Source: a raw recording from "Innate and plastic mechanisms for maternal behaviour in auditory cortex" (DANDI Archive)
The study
Virgin female mice can learn to retrieve isolated pups while co-housed with a mother and litter. The authors imaged calcium in excitatory or inhibitory neurons of the auditory cortex of female mice while playing tones, pup distress calls, or calls morphed in tempo, to ask how much of the cortex's sensitivity to calls is innate and how experience shapes it.

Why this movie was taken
It is one of many recordings. NV84 (C57BL/6) is a pup-naive virgin, never co-housed, imaged on three consecutive days as a control for hearing calls under the microscope; this is day 1. Prototypical calls (the most common interval between syllables) and non-prototypical calls were played; sound times are not stored. One grey panel: in vivo two-photon imaging of a calcium indicator (type not recorded) in excitatory neurons; a cell brightens as calcium rises with firing. 3.9 frames per second; the clip runs 0 to 58.62 s, from raw frames 194-427 of 1220. A running mean of 5 frames (1.3 s) and slight spatial smoothing blur fast changes. Contrast is fixed; motion and bleaching are uncorrected, so tissue shifts can mimic brightness changes. Fine flicker is photon noise. Scale is not recorded; the picture may be rotated or mirrored. The clip was not chosen for its content and may be uneventful.

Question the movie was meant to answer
Which excitatory neurons, if any, change their calcium signal while calls are played to a pup-naive female, and does this differ between call types?

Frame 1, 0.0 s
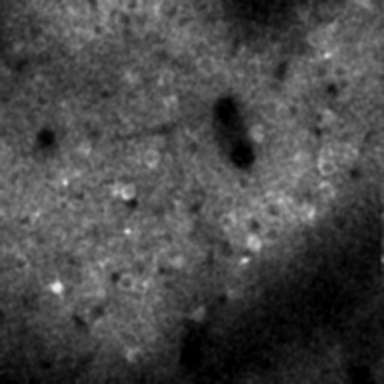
The excitatory neurons of auditory cortex sit here in a dense felt of their own dendrites and axons. Many somata appear as rings, because the calcium indicator fills the cytoplasm and is largely kept out of the nucleus; the diffuse glow between them is neuropil. Blood vessels carry no indicator, so the elongated dark trunk and the thin dark line are probably a penetrating vessel and a capillary. Small dark holes are small vessels or unlabelled cells, such as interneurons and glia. The broad dark flank is probably tissue shadowed by a surface vessel, where activity would be hard to detect.

In auditory cortex generally, thalamic and local excitatory input drives sparse spiking, held in check by inhibition. Spikes open voltage-gated calcium channels, and the indicator reports the rise for a second or more afterwards. The experiment asks whether a female without pup experience already has neurons responding to pup calls, and whether syllable tempo matters.

At this moment most somata barely exceed the neuropil, consistent with low firing. A few cells and compact spots are brighter, including a pair of adjacent somata, but one frame cannot separate recent spiking from strong expression or an overfilled, unhealthy cell. Only brightening and decay would show activity.

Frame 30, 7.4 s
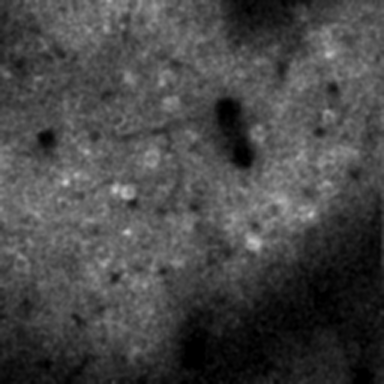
Two sites behave like briefly active excitatory neurons, while most of the wider population stays quiet. The brightest compact body at the start loses most of its signal within 1 s, so it was probably caught at the end of a calcium transient, as pumps and exchangers cleared calcium after a burst. A spot beside the bright cell bordering the shadow fades in step with it. The two may therefore be the tail of one shared event, although a brief tissue movement before the clip could leave the same trace. A small spot below the adjacent pair then brightens at about 2.6 s, with a fainter glow beside it, falls back by 3.6 s, and rises more weakly near 5 s. This fits two short bouts of spiking, the spot perhaps being a dendrite or the cap of a soma.

Near 3.6 to 4.6 s the neuropil brightens by a few per cent, and the first body, a small spot beside the one below the pair and a soma at the lower margin each rise weakly. That fits a small swell of shared input. The pair itself stays steadily bright, pointing to strong expression or high resting calcium rather than a burst. Capillary and unlabelled holes keep their contrast, so focus explains little of this. Without sound times, none of it can be called a pup-call response.

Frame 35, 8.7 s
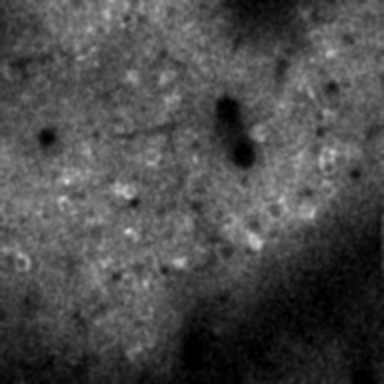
The local population begins a weak, brief rise in activity as the tissue slips slightly sideways; no strong burst stands out. From about 7.9 s the neuropil brightens by several per cent, and a compact body between the pair and the shadowed flank climbs from near its surroundings to a clear glow by 8.7 s. A cell beyond the penetrating vessel and a flat patch beside the spot below the pair brighten modestly over the same second. Shared synaptic input would raise calcium in many fine processes and a few somata together, which fits this pattern.

The sideways slip, well under a tenth of a soma's width, starts just before, so a small movement by the mouse may have accompanied the rise or contributed to it. The adjacent pair and central ring do not dim, and the unlabelled holes and the capillary keep their contrast, so there is no clear sign that somata are entering and leaving focus. The small spot below the pair stays moderately bright without a new flare.

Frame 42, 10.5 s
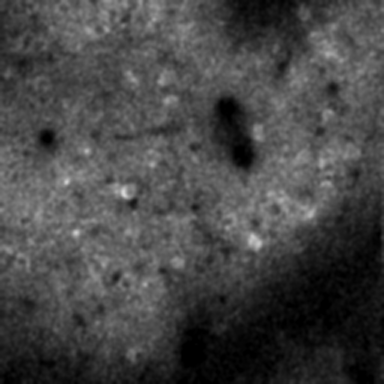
The weak population rise passes, and one small structure becomes active as others fade. The neuropil peaks near 9.2 s and is back close to its earlier level by 10.2 s, while the compact body between the pair and the shadowed flank peaks near 9 s and dims over the next second and a half. That rise and decay within about three seconds fits a small calcium transient. A spot to one side of the site below the pair climbs from 9.2 s, peaks near 10.2 s and is still bright at 10.5 s. It also rose weakly near 4.3 s, so it is probably a dendrite or soma cap that fires intermittently. The first bright body and a soma at the lower margin show weak, brief rises over the same second, again hinting at shared input.

The site below the pair sinks to its lowest level so far. The tissue stays slightly displaced sideways, but it makes no fresh step at 9.2 to 9.7 s, and the unlabelled vessels and cells keep their contrast, so a change of optical section is not needed to explain these changes. The bright cell bordering the shadow persists, which fits strong expression or sustained high calcium.

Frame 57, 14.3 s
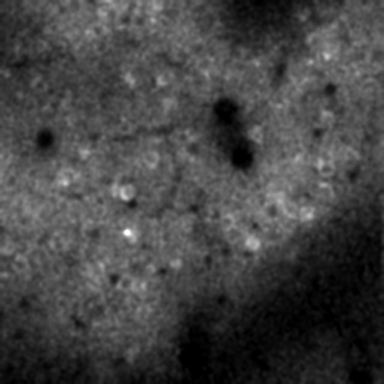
One excitatory neuron below the adjacent pair fires a strong burst, the clearest calcium transient so far. Barely above neuropil at 11.3 s, it is brilliant by 12.0 s, peaks near 12.5 s, then fades over about two seconds to a small core with a dim flank. Such a fast rise and slower decay fits spikes opening calcium channels, followed by extrusion, buffering and slow release of calcium from the indicator. The pair beside it barely changes, so a focus shift cannot easily explain it. This is the site that flashed earlier, and those flashes were probably weaker bouts.

No neighbouring soma joins in comparably, although the neuropil brightens by a few per cent at the peak. That is consistent with sparse cortical firing, either spontaneous or sound-driven; in awake rat auditory cortex a sound typically drives fewer than 5% of neurons strongly at any instant (PMC2214813). Meanwhile the spot that appeared at 9.7 s dims gradually between about 11 and 13.3 s, as expected if calcium were clearing.

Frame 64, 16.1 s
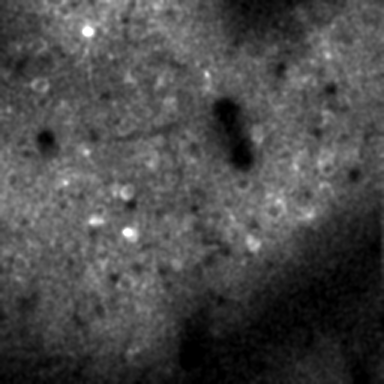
Several neurons begin to fire in quick succession, with no sign that the tissue has changed depth. A flat bright body beside the recently active neuron climbs from 14.6 s and peaks near 15.6 s, and a spot near the penetrating vessel peaks over the same half-second. They lie far apart, so shared input is a natural explanation. The flat body is a different structure from the side spot that faded by 13 s. The neuron below the pair brightens again from about 14.6 s and reaches a second maximum by 15.6 s while the pair beside it stays steady, so this is probably a second burst.

A compact cell in the upper tissue, at neuropil level at 15.1 s, is brilliant by 16.1 s, and a thin process, probably a dendrite, becomes visible below it; calcium rising in soma and process together fits spiking. A ringed soma farther out in the upper tissue is just starting to climb. The penetrating vessel, the capillary and the unlabelled holes are unchanged across these onsets, which favours firing over cells entering focus, though only the decays will settle it.

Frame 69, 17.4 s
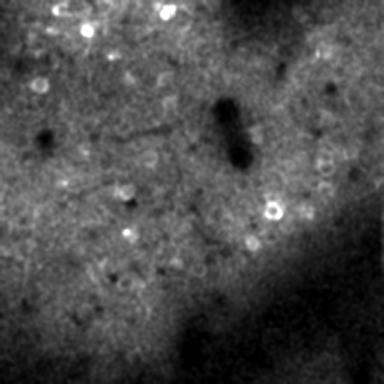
Several excitatory neurons fire within about a second of each other, the first broad bout of population activity in the movie. The best case is the ringed soma between the penetrating vessel and the shadowed flank. It lies at neuropil level until about 15.9 s, brightens gradually from 16.1 s, then steeply from 17.2 to 17.4 s, while its nucleus stays dark and the cell bordering the shadow changes little. That fits spikes raising cytoplasmic calcium.

In the upper tissue, two touching bodies appear by 16.6 s and saturate, an elongated outline nearby strengthens, a small spot joins, and a ringed soma farther out peaks near 17.2 s. The compact upper cell stays saturated while its process fades. The neuropil brightens by about 6% as well. In mouse visual cortex such neuropil signals reflect the pooled activity of many axons and dendrites (PMC5519560), so shared synaptic drive, from a sound, arousal or spontaneous network activity, is plausible. Vessels and unlabelled holes keep their contrast, so focus is unlikely to create this cluster.

The flat body and the spot near the vessel fade steadily to near baseline by about 17.4 s, as expected after a short burst. The neuron below the pair also begins to fade after its second burst.

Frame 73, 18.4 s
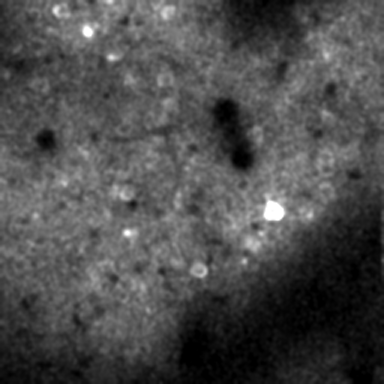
The ringed soma between the penetrating vessel and the shadowed flank is still firing, or its indicator is still catching up with a long burst, which strengthens the case for a true calcium transient. Its rim thickens steadily, and by 18.4 s the whole body is saturated. The dark nucleus disappears, probably because bright cytoplasm above and below swamps it, although nuclear calcium signal could add to this.

A second ringed neuron, near the shadow's lower edge, climbs from a faint outline at 17.4 s to a clear rim at nearly twice the brightness by 18.4 s while keeping its size, so it is probably firing too. A row of bright beads below the central ring and a small spot at the shadow's edge also begin to rise, perhaps axon varicosities or stretches of dendrite.

In the upper tissue, the two touching bodies dim from about 17.7 s and the ringed soma farther out falls back to near its starting level, consistent with calcium clearance after brief bursts. The small upper spot and elongated outline stay bright. The neuropil is still raised, so the bout continues while its members change. Recruitment by a call remains unproven.

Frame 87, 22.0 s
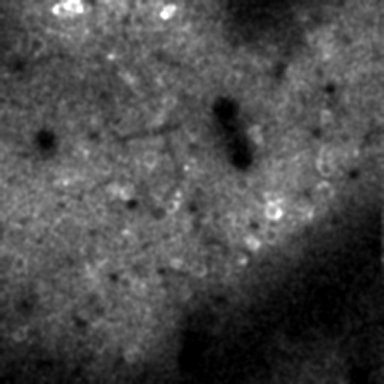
The two ringed neurons near the shadowed flank are now clearing calcium, which confirms both as probable transients. The one nearer the penetrating vessel loses its saturation gradually, its nucleus re-emerging as a dark centre from about 19.7 s, then its rim drops more steeply between 21.5 and 22.0 s. This slow decay suggests a long burst or continued spiking. The neuron at the shadow's lower edge fades faster, mostly between 19.5 and 20.7 s, leaving a faint ring in place. The neuron below the pair also dims, and the compact upper cell decays after 18 s, strengthening the case for firing.

The population bout is renewed rather than simply passing to other cells. The elongated upper outline never went dark, and a soma touching it joins from 19.7 s and saturates by 21.0 s. The two touching bodies that fired near 17.4 s, dim at 20.5 s, are brilliant again by 21.5 to 22.0 s. Over the same second the small upper spot, the beaded process below the central ring and the spot at the shadow's edge peak once more, and the neuropil reaches about a tenth above its resting level. Several distant sites peaking together with the neuropil suggests a second shared volley, while vessels and unlabelled holes stay unchanged.

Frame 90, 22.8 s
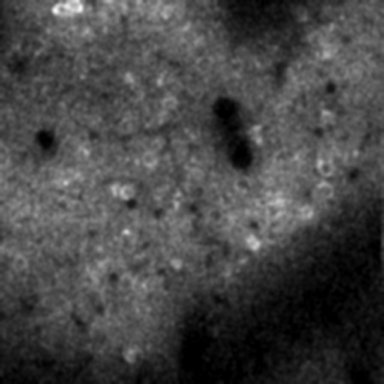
The population bout ends, with several neurons and the neuropil losing calcium signal almost together. The ringed soma between the penetrating vessel and the shadowed flank falls steeply, most of it between 21.8 and 22.8 s, to a patchy glow only slightly above its level before the burst, when it was no brighter than the neuropil around it. This is therefore the expected end of a transient. The two touching upper bodies, the small upper spot and the beaded process below the central ring drop over the same steps, and the neuropil sinks from about a tenth above rest to near rest.

Such a common ending fits withdrawal of shared excitation, or rising inhibition, followed by calcium extrusion. A small depth shift could sharpen the fall, but vessels and unlabelled holes keep their contrast and the tissue does not slip sideways, so nothing seen requires one. The elongated upper outline and the soma touching it stay bright with distinct rims, dimming only slightly, so these cells are either still firing or clearing more slowly.

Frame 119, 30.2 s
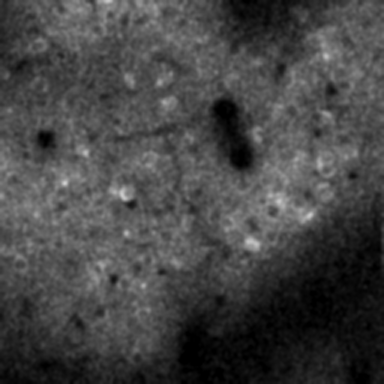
Strong firing subsides in most of the population over these seven seconds, while one upper group becomes active a second time. The touching upper somata, still very bright at 22.8 s, are near neuropil level by 25 s, flare again near 27.6 s, and are almost gone at 30.2 s. The second flare comes mainly from only one of them, so the neighbours do not fire as a unit. The adjacent pair and the cell bordering the shadow stay bright throughout, so a whole-field dimming is unlikely.

A different ringed cell at the shadowed flank, next to the bright cell bordering it and not the one that fired near 18 to 20 s, roughly doubles its signal between 23.0 and 24.6 s and then fades unevenly by 27.6 s. The tissue is steady over this time, so a modest calcium transient is likelier than a pass through focus. A soma beside the penetrating vessel brightens weakly near 28.9 s and returns to its starting level by 30.5 s, probably a small burst. A soma at the lower margin fades gradually from about 25 s, probably clearing calcium. No shared volley like the last one is visible, and no call response can be assigned.

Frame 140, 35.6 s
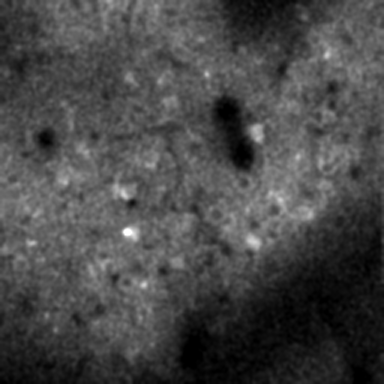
An excitatory neuron against the penetrating vessel fires a strong burst, one of the clearest transients so far. Its faint ring brightens just after 31.0 s and saturates by 32.0 s, when a thin process, probably a dendrite, lights up from the soma toward the shadowed flank. Spikes spreading back into the dendrite could open calcium channels there. The process has nearly faded by 32.8 s, while the soma dims more slowly and remains above its starting level at 35.6 s. A thin branch has more membrane per volume, so it may clear calcium faster, much as neocortical spines outpace their parent dendrites (PMC2034355), though a small focus shift could also hide it.

The repeatedly active neuron below the adjacent pair brightens by 32.0 s, stays high, then flares again, with its flank, at 34.8 s before shrinking, which suggests a second bout. The pair stays bright and the central ring visible through both onsets, and the tissue is steady, arguing against focus. Their onsets nearly overlap but their peaks do not, and the neuropil stays at its resting level, so these look like individual bursts rather than a broad volley. Without sound times, shared call drive is unproven.

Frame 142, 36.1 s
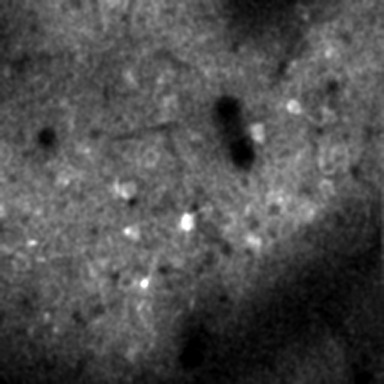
Four separated sites start to brighten almost together, the closest thing to a shared volley since the bout near 17 to 22 s. A compact neuron between the one below the pair and the cell bordering the shadow goes from a faint patch to near saturation within about half a second. A spot in the lower tissue, already visible, brightens over the same steps and gains a thin process, probably a dendrite. Beyond the penetrating vessel, a third soma emerges from neuropil level, and a small spot far on the other side of the pair flares from 35.6 s. The neuropil brightens across the field at the same time. Common thalamic or local input could recruit such a scattered set, driven by a sound, arousal or spontaneous network activity, though the averaging hides any short delays between them.

The tissue also begins to slip sideways at about 35.6 s, and fine texture changes abruptly, so the mouse may have moved. Unlabelled holes keep their contrast and the pair and vessel-side soma change little, so a large focus shift is unlikely, although a small one could add to the fainter sites. The neuron below the pair dims, probably clearing calcium after its second bout. The decays will test all four.

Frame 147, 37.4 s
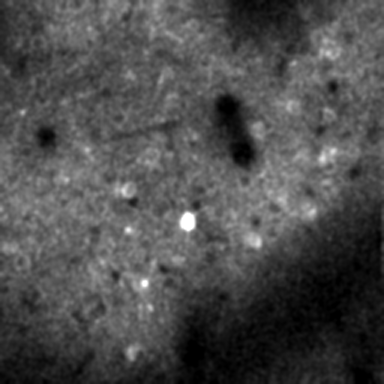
The compact central neuron sustains a strong burst, while its apparent partners fade, so the shared volley remains possible but its members behave differently. The central soma grows and stays saturated from 36.3 s onward. Two thin processes, probably dendrites, are clear on opposite sides at 36.6 s and fade by 37.4 s, much like the dendrite of the vessel-side neuron earlier. Either calcium clears sooner in these fine branches or they slip out of section.

The third soma, beyond the penetrating vessel, peaks near 36.6 s with its own thin process, then drops to a faint ring by 37.4 s, and the small spot on the far side of the pair is back near rest by then too. Those short rises and falls favour brief spiking. The lower spot stays bright until 36.9 s and then weakens with its process. The neuropil peaks near 36.6 s, more than a tenth above rest, and begins to fall, so activity in many fine processes seems to rise with the volley. The tissue keeps slipping sideways, so movement or arousal may accompany it. A soma at the lower margin brightens, and the vessel-side soma keeps dimming gradually, consistent with calcium clearance after its earlier burst.

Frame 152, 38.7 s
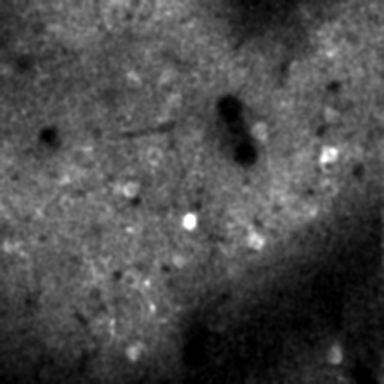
The compact central neuron is probably still in a sustained burst, or its indicator has not yet left saturation. Its outline shrinks only slightly, as expected if calcium is starting to fall, while the tissue continues to slip sideways.

Beyond the penetrating vessel, a cell close to the shadowed flank brightens steeply by 37.6 s and saturates in patches by about 38.4 s. The small ring directly below it changes little in comparison, so firing is the likelier explanation. A soma inside the shadowed flank emerges from 37.9 s and more than doubles its signal by 38.7 s. The shadow therefore does not hide every cell, though this one may be firing or just entering section.

In the lower tissue, the bright spot weakens as a second spot strengthens along a faint connecting process. The sideways slip, about a fifth of a soma's width, is far smaller than the distance between them, so it cannot carry one spot onto the other. They may be two parts of an active dendrite or two cells with different timing; a slight change of depth remains possible. The neuropil is still raised but falling from its peak, as if the volley is giving way to later, individual activity. The vessel-side soma is close to its resting level.

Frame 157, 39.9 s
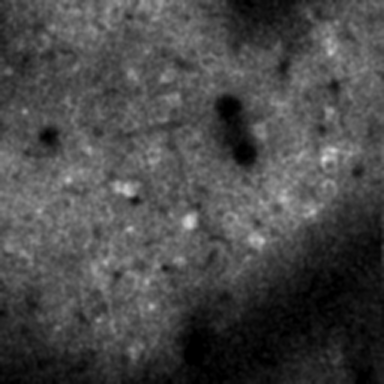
The compact central neuron is now clearing calcium, which supports a true burst. It leaves saturation by about 39.0 s and dims step by step while its soma stays in place, as expected if firing has slowed and pumps and exchangers are catching up. The vessel-side soma also lies near neuropil, after the tail of its earlier transient.

Several other sites lose signal together between about 39.2 and 39.9 s: the soma inside the shadow, the second of the lower spots, and the normally steady cell bordering the shadow, which had brightened slightly during the volley. The neuropil sinks over the same time, so this may be the end of the shared activity. The tissue is at its greatest sideways displacement and makes a brief extra jump near 39.9 s, so a small change in section could contribute, although the unlabelled holes keep most of their contrast.

The patchy cell beyond the penetrating vessel is fading from its peak but is still clearly bright at the end, a slower decline that fits calcium clearance better than a pass through focus. No new burst is evident.

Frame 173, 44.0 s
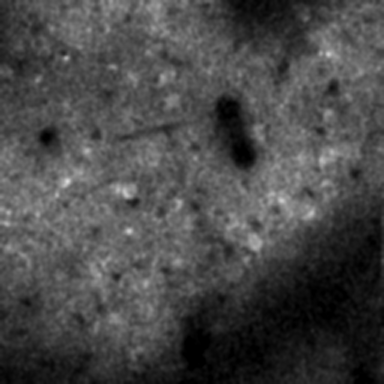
The compact central neuron finishes clearing calcium: it dims step by step from 39.9 s and is close to neuropil by 42.7 s. That long, graded decline fits the end of its burst.

The patchy cell beyond the penetrating vessel, near the shadowed flank, probably fires again. It sinks almost to its resting level by 41.7 s, is brilliant by 42.7 s, still high at 43.3 s and mostly faded by 44.0 s. The tissue stays displaced without a new step at the onset and the ring beneath it changes little, so spiking is likelier than focus. A soma farther out brightens and fades over nearly the same steps, and the neuropil rises by about 5% near 43 s, so shared input is plausible.

A faint line of beads, perhaps an axon or thin dendrite, appears between the adjacent pair and the round vessel by about 42 s and brightens toward 43.5 s, another hint of activity in fine processes. The tissue begins sliding back toward its earlier position after 43 s, which may hasten the last part of the fades. The spot below the adjacent pair stays at a low level, with no sign of a new burst.

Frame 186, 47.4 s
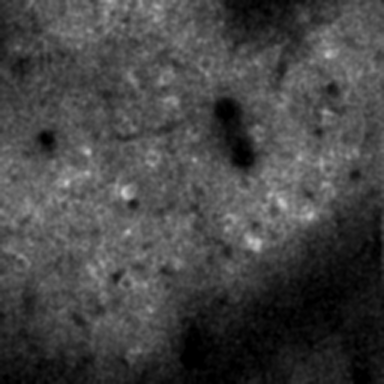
The excitatory population is mostly quiet over these three seconds, with no neuron repeating the saturating bursts seen earlier. The best candidate for activity is a tiny spot between the central ring and the penetrating vessel: only a faint point at first, it is bright by 46.1 s, brightest near 46.6 s and fading by 47.4 s. A brief calcium rise in a dendrite or the cap of a soma is likely, although a fine structure crossing focus is not excluded while the tissue settles. The soma beyond the vessel that rose near 43 s brightens again, more weakly, near 45 s, and the line of beads between the pair and the round vessel shows once more at about 45 to 45.5 s before fading.

The spot below the pair dims slowly without flaring. The neuropil returns to its resting level and the tissue slides back most of the way to its earlier position, so activity and movement subside together. The cell bordering the shadow separates into patches without a clear transient.

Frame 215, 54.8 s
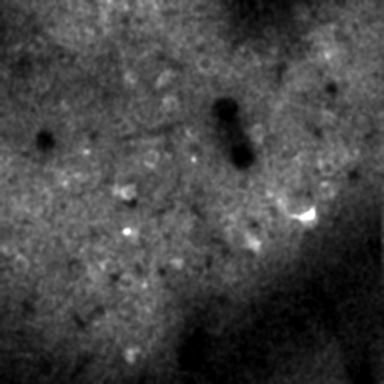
Excitatory neurons resume firing one after another, then several sites brighten together. The vessel-side soma flares first: its faint ring fills brightly by 48.6 s, peaks near 49.1 s, then dims to an outline by about 52 s while the vessel hardly changes. That fits a calcium transient and clearance, another burst in the cell active near 32 s. A ringed soma near the shadowed flank brightens around its dark nucleus at 53.5 s and is dim again by 54.8 s. Its ring was visible beforehand, so a brief burst is likelier than focus.

By 54.8 s, a neuron at the shadow's edge saturates with a tapering process, probably a dendrite, while the nearby cell bordering the shadow stays steady. The spot below the pair and the tiny spot near the central ring brighten too, and a soma at the lower margin has been climbing since about 53 s. The tiny spot's return favours activity over my focus alternative. The tissue stays in place and the neuropil does not rise, so these look like a few individual bursts overlapping rather than a broad volley, although common input to this small set is possible. Without sound times, no call response can be assigned.

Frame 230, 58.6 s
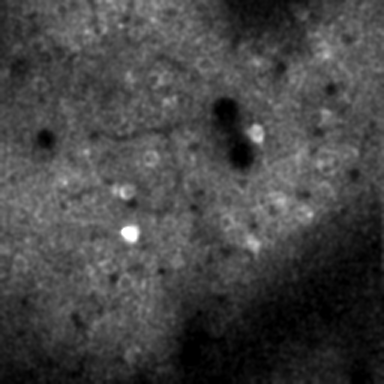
Two repeatedly active excitatory neurons probably enter new bouts as a third falls quiet. The neuron at the shadow's edge holds saturation until 55.3 s, then drops by 56.1 s to a small spot without its process. A faint ring around a dark nucleus is left by 57.3 s, back at the level it had before firing, consistent with calcium clearance. The tiny spot near the central ring also vanishes, and the soma at the lower margin fades over the same two seconds, so the brief overlap of activity near 55 s has ended.

The vessel-side soma climbs gradually from about 56 s, while the neuron below the pair, brightening steeply until about 56 s, shrinks slightly and then swells to saturation between 57.3 and 58.6 s. The vessel, central ring and pair stay visible and the tissue is steady, which favours spiking. These two cells also overlapped near 32 s, so they may share input, yet their onsets differ again. The neuropil stays at rest, so no wider volley accompanies them. The clip ends before either decays, and without sound times neither can be tied to a call or call type.

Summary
In auditory cortex, excitatory neurons spike when thalamic and local input outweighs inhibition. Spikes open calcium channels and the indicator brightens; pumps and exchangers then clear the calcium over seconds. Here most somata stayed near neuropil level while a few fired strong bursts, some alone and some in two broader bouts. The first bout (about 16 to 22.5 s) drew in a ringed soma near the shadowed flank, several upper somata, some twice, and fine beaded processes, and ended almost together. The second (from about 35.6 s) began at four separated sites within half a second, led by a compact central neuron that held a saturated burst until about 38.7 s and cleared by 42.7 s. In both, the neuropil rose about a tenth above rest, as if many axons and dendrites were active. Between and after them, bursts were more individual: the neuron below the adjacent pair (11.8 to 14 s, again near 16, 32, 34.8 and 55 s, saturated at 58.6 s), the vessel-side soma (weakly at 28.9 s, strongly at 32 s, again at 49 s and rising at the end) and a neuron at the shadow's edge (54.3 to 56 s). The pair stayed bright throughout, suggesting strong expression or high resting calcium. The tissue slipped sideways at about 7.5 to 12 s and 35.6 to 45 s, but unlabelled holes kept their contrast, so large depth shifts are unlikely.

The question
The movie answers this partly. It shows which neurons change: most clearly the neuron below the pair (16.1 and 58.6 s bright, 30.2 s dim), the vessel-side soma (58.6 s against 30.2 s), the compact central neuron (38.7 s, near neuropil at 0 and 58.6 s) and, between these frames, a ringed soma near the shadowed flank (17 to 22 s). It does not show that any change was a response to calls, because sound times are missing and auditory cortex also fires spontaneously. It says nothing about prototypical versus non-prototypical calls. Nor does the quiet majority prove unresponsiveness: weak responses could be lost to averaging or saturation, and sounds typically drive fewer than 5% of auditory cortical neurons strongly at once, as measured in awake rats (PMC2214813).

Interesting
1. The neuron below the pair and the vessel-side soma were active together near 32 s and from about 56 to 58.6 s, with different onsets. They may share input or belong to one ensemble, but the vessel-side soma's burst near 49 s had no clear partner. Confidence is low. Correlate both over the whole recording against shuffled data, with and without sound.

2. Thin processes lit up with bursting somata and faded sooner (32.0 to 32.8 s; 36.6 to 37.4 s). Back-propagating spikes and faster clearance in thin branches could explain this; neocortical spines, with more surface per volume, do decay faster than their parent dendrites (PMC2034355). Confidence is moderate for dendritic calcium, low for faster clearance, since small focus shifts also hide processes. Faster volume imaging with a calcium-insensitive label would test it.

3. The two multi-cell bouts came with a rise in the neuropil, and the second began as the tissue slipped, whereas the first had no slip. A call, spontaneous network activity or arousal could drive them. In mice, brief whisking with body twitches modulates about 6% of auditory cortical neurons (PMC13326863), so the second could accompany a twitch. Confidence is moderate for shared activity, low for its cause. Record running and facial movement with sound times, and compare silent with call periods.

